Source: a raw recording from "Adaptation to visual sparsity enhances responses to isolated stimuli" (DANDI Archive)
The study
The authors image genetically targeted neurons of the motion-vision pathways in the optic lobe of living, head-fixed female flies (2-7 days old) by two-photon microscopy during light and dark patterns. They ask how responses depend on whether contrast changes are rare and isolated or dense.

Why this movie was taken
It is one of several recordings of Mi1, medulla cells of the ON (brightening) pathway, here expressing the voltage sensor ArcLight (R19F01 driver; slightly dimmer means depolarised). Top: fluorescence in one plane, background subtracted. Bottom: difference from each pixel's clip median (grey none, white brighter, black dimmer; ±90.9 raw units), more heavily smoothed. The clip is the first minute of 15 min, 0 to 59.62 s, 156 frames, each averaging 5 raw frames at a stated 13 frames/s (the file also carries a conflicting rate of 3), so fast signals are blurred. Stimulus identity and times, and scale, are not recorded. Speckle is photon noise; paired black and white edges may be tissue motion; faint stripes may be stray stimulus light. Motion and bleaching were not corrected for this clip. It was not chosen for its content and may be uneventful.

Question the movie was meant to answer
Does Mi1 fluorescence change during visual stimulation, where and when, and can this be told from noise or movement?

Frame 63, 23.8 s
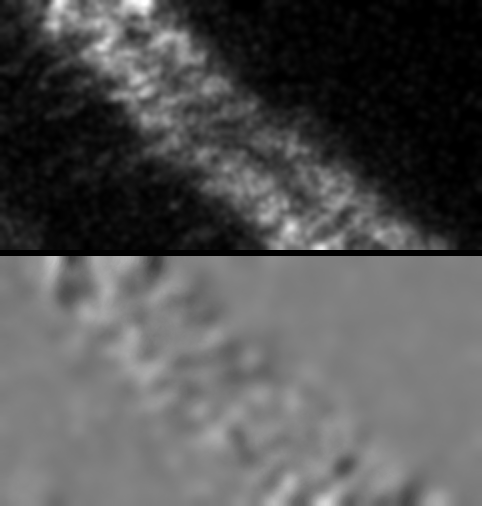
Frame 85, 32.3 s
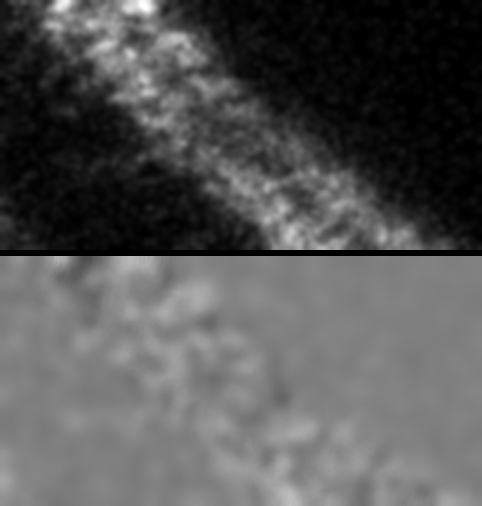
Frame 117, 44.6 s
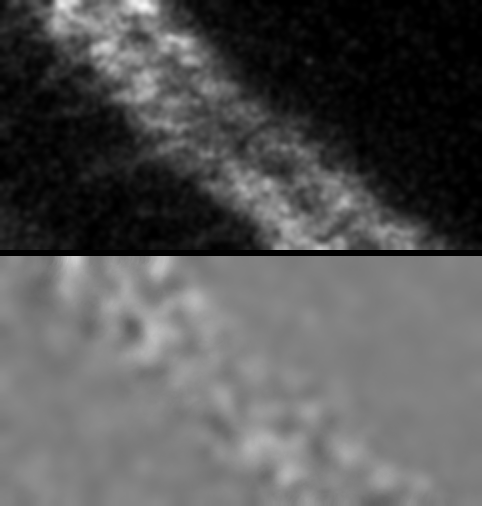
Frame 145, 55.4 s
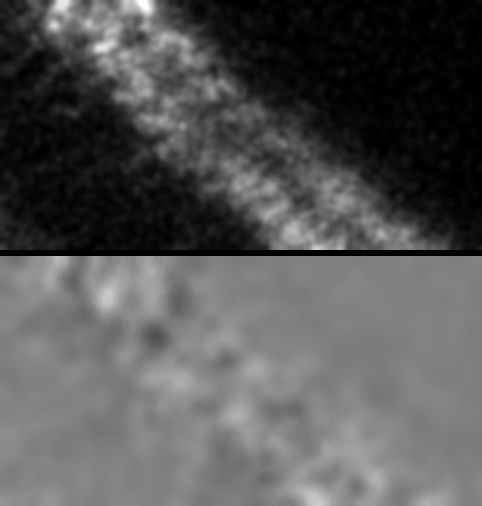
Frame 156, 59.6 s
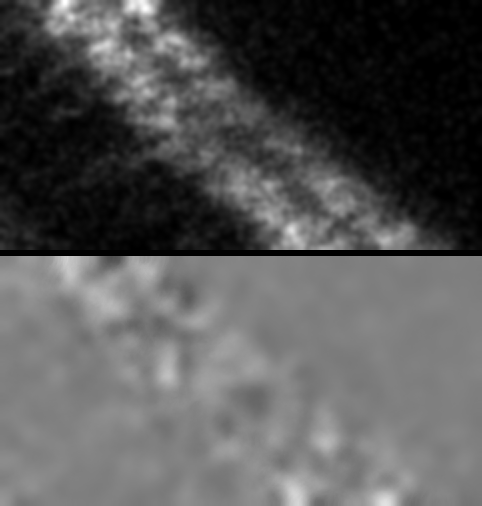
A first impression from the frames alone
Two-part light response: sharp onset dimming, fast rebound, then a second dimming that grows until light-off. ArcLight dims along the band at the start of the noisy (probably lit) phase, returns close to its bright level within about one frame, then dims again until the noise ends. It is clearest at 57.3 s (dim), 57.7 s (bright although the tissue is still mottled) and 58.8 s (dim). Similar sequences occur at 40.8-42.3 s and 49.2-50.8 s. A transient ON response that simply decays to a plateau would not make the late dimming grow. Mi1 may depolarise, be repolarised quickly by inhibition or adaptation, then depolarise again as that inhibition adapts. Alternatively, the display may change within its lit phase, for example from a flash to a moving or flickering pattern. The shape is visible; the cause is a guess.

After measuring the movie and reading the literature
Mi1 light response dips, rebounds, dips again
When the screen appears to switch on for about two seconds, the voltage sensor in one fly's Mi1 neurons dims sharply, largely recovers within about half a second, then dims again until the light goes off (9 of 12 cycles); three other flies show weaker versions, and neither the picture on the screen nor the cause is known.

The tests that would decide the cause could not be run: no stimulus file, raw frames, voltage-insensitive control or inhibition block is available. What follows establishes a fluorescence shape, not a mechanism.

Mi1 cells carry the brightening signal into the fly's motion circuits. Here their ArcLight fluorescence follows a strict cycle. Noise in unlabelled tissue, taken as stray display light, is on for about 2.1 s every 4.07 s, and the Mi1 band is dimmer while it is on.

The dimming has two parts. The band falls 7.7% by 0.3 s, recovers to -2.4% at 0.7 s, sinks to -6.8% at 1.9 s, and returns within about 0.4 s of light-off. The rebound occurs in 12 of 12 usable cycles and the second dimming in 9 of 12 (p=0.007; permutation p=0.0004). The reader's named moments show it directly. It appears in both strata and survives motion regression. Simulated five-frame averaging of a transient decaying to a flat plateau never produced it. The excerpt is one minute of fifteen.

Three of four other ArcLight flies show a weaker form, with both parts in 8, 9 and 9 of 14 cycles. Evidence there is mixed. In 16123851 the second part is under 1% and is a plateau. In 16123790 it fails the fixed-window test (p=0.36) though its slope is significant (p=0.007). In 16123755 it is noisy. Growth until light-off is therefore clear in one fly. The fourth fly drifts too much to read.

My best guess is a voltage step response with an undershoot: depolarisation, pull-back by adaptation or inhibition, partial release. A plausible partner is C2, a GABAergic feedback neuron that contacts Mi1. It has a transient-then-plateau light response, and silencing it enlarges Mi1's calcium peak (PMC13211874). That paper, the nearest I opened, describes intact Mi1 calcium as transient then plateau; the second dimming is what remains new.

The main rival is a picture that changes inside the lit phase. Stray-light noise is flat throughout, which argues against a mean-luminance change, but a mean-balanced pattern would look the same. Acidification of the pH-sensitive sensor is less likely because recovery at light-off is quick; ArcLight's fast kinetics would not create a rebound.

The source paper's text was not found, so it may plot this trace. Ten searches found no matching Mi1 voltage time course, but the classic Mi1 patch and voltage-imaging papers were not reachable.

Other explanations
1. The picture changes inside the lit phase (flash then motion, or flicker around a constant mean). Probability about 0.35. For: the study uses structured patterns and the flies share a schedule. Against: stray-light noise and its row/column structure are flat. Cycle-specific deviations do not correlate between flies (r -0.15 to 0.15), but that does not exclude an identical sequence in every cycle.

2. Slow non-voltage dimming of ArcLight, such as acidification. Probability about 0.1. For: its fluorophore is pH-sensitive, pKa about 7.1 (PMC4242678). Against: quick recovery at light-off; that paper argues the voltage signal is not simply environmental pH. Sensor kinetics of tens to about 100 ms would blur a rebound, not make one.

3. Motion, background subtraction, averaging or noise. Probability under 0.05 for the main movie. Against: motion-corrected result unchanged, corner flat, simulation negative. For the second dimming in 16123790 and 16123755 noise is a more serious rival.

4. Transient decaying to a flat plateau. Rejected for the main movie (0 of 300 simulated runs in each of 6 settings); not firmly rejected for 16123790 and 16123755.

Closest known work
PMC13211874 (passages opened) is nearest. Same: Mi1, full-field light, early peak that falls, and GABAergic C2 input shaping it. Differs: GCaMP6f calcium, 5 s flashes, and the text reports decay to a sustained plateau; its figure was not seen. Left as new: a second voltage-sensor dimming after the rebound.

PMC4242678 (passages opened): ArcLight kinetics and pH sensitivity; used to weigh sensor artefacts.

PMC8637050 (passages opened): ArcLight dims on depolarisation in fly neurons; no Mi1 light response.

PMC8371135 (passages opened): Mi1 only in a circuit diagram in the passages shown. PMC11450186 (opened, no match for the search words).

From memory, leads only: Mi1 patch recordings (Behnia 2014), ASAP2f imaging (Yang 2016).

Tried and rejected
- Motion regressed out, result unchanged; cycles 1-2 excluded.
- Background-subtraction offset: corner flat.
- Averaging and folding artefact: simulated, does not produce the main result.
- Luminance change in the lit phase: none seen in noise; a balanced pattern not excluded.
- Shared per-cycle stimulus content: no residual correlation.
- One stratum or one end only: rejected.
- 16123866 high-passed: no usable cycle.
- GCaMP movie: different stimuli.
- Reader's "returns close to its bright level": true of single cycles such as 57.7 s; on average about 85% here. Deblurred recovery near 0.7-0.9 s is about 46% in 16123851, 52% in 16123790 and 78% (noisy) in 16123755.
- Reader's "grows until light-off" as a general rule: rejected; clear in the main fly only.

